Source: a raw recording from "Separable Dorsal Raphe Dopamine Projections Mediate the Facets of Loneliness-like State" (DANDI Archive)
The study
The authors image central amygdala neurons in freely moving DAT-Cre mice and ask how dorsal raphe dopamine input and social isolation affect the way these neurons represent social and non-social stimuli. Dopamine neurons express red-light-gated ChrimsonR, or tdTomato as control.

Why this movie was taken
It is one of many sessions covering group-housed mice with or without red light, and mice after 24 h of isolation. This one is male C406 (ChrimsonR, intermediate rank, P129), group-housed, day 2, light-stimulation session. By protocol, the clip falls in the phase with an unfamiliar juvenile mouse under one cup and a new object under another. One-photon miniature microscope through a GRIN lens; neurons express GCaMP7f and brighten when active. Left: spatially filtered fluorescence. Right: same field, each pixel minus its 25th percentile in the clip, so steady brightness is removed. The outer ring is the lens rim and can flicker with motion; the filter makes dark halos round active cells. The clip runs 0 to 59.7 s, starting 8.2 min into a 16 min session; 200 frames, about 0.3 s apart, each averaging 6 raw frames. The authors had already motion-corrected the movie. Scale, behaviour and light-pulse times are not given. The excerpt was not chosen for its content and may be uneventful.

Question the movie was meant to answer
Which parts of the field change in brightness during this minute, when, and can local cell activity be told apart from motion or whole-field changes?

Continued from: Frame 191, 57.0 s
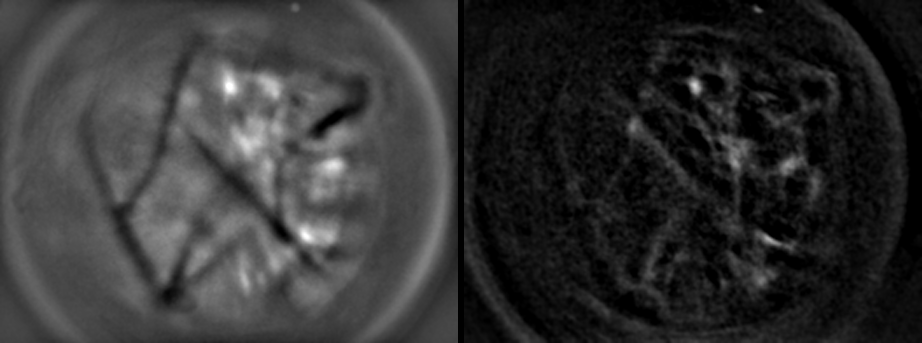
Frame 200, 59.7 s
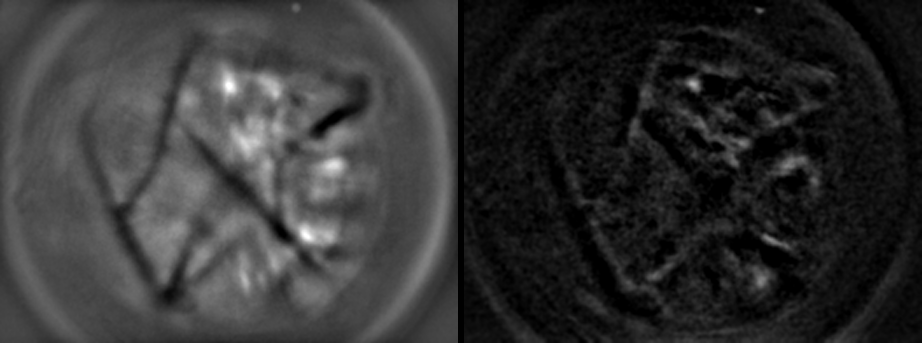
One upper-cluster neuron, or tight group, still holds most of its calcium after its onset near 56.7 s. It stays compact and in place, peaks at about 57.3 s and keeps roughly four fifths of that signal at 59.7 s, so it probably continues to fire weakly. The patch that appeared beside it at 56.7 s does not return, but the tissue stays displaced throughout, so it may be hidden, or may never have been a separate active cell.

A patch just beyond the diagonal vessel's lower end strengthens up to 57.3 s and then holds through 59.7 s, making a weakly active cell there likely, although displacement raises its signal. The lens-edge patch also persists, but its arc follows a cluster edge and probably includes displacement. The streak nearby weakens and returns with the outlines, so it is motion.

Outlines ease only slightly at 57.6 s, then displacement grows to the largest of the minute by 59.4 s, with the vessels darkening on one flank together. The minute ends with sparse local activity. A uniform change would be removed by the filter, and light and juvenile effects remain unresolved.

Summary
Central amygdala neurons are mostly GABAergic. They inhibit one another and receive dorsal raphe dopamine input, so small groups can be recruited or suppressed as inputs change. Their firing admits calcium, which GCaMP7f reports with a fast rise and slower fade. In this minute, activity turned over among a few neurons, or tight groups, on the densely labelled side. Neighbours below the diagonal vessel fired in turn at 2.4 to 4.5 s. Upper-cluster and lens-edge cells became active within about a second or so of one another at 7.2 to 9.3 s. A cell beside the short thick vessel was active from about 11 to 18 s. Four separated sources began to rise within about 0.6 s near 24.6 s, then diverged; the elongated one below the diagonal vessel, which had fired at 2.4 s, climbed to a plateau at 29 to 31 s and declined steadily to a trace by about 50 s. A second near-synchronous group began at 39.3 to 39.9 s near the lens edge, the thin vessel and the diagonal vessel's end. An upper-cluster site active at 6.6 s fired again at 37.8 s. Briefer bursts followed at 50.4 and 51.9 s, and one cell rose from 56.4 s. Tissue displacement repeatedly interrupted this.

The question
Partly answered. Compact sources in the upper cluster, near the lens edge and below the diagonal vessel changed brightness locally. The spatial filter removes uniform changes, so a whole-field rise cannot be tested here. Activity is best supported where sources rose or held their place while the tissue was nearly still: 6.3 to 6.6, 24.3 to 25.5, 39.3 to 40.8, 49.8 to 50.4 and 51.6 to 51.9 s. The source below the diagonal vessel at 29.7 s is clearest, being obvious even before baseline subtraction. Motion is recognisable when vessels gain paired bright and dark flanks, as intermittently at 19.2 to 22.8 and 44 to 48 s, around 28 to 30 s, and for most of 52.5 s to the end. These shifts reach only about half an original pixel, yet weak sources cannot be judged then. The dark vessel bands at 9.9 s are not explained by sideways motion; focus or blood content may be. Effects of light or the juvenile cannot be assigned, and single cells are not proven.

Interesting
First, recruitment was twice tightly clustered in time, near 24.6 and 39.6 s. Brief shared input or disinhibition could produce this. Red light need not: in a light-off session from the same mouse, at least eight separated sources rose within about a second. I am confident of the timing, not of the cause. Aligning onsets to light pulses and behaviour, with time-shuffled controls, would test it.

Second, the source below the diagonal vessel rose for more than four seconds and took about five to eight seconds from its peak to halve, against about three after its first burst. Persistent firing is likely, but many sources here halved only in four to six seconds, so slow calcium removal or buffering by the indicator may contribute. Slice recordings of identified cells with known spike counts would separate these. Where one cell near the thick vessel faded as another rose at 32 to 36 s, its fade had begun six seconds earlier and did not speed up, so local inhibition is not supported.

Third, the strip beside the thin vessel brightened with other sources near 39.9 s, before a compact source within it fired at 50.4 s. Neuropil, dendrites, deeper cells or reduced blood volume could contribute. I am moderately confident of a cell, and unsure about the strip. A calcium-independent reference channel or labelled plasma would separate them, with two-photon imaging to resolve depth.

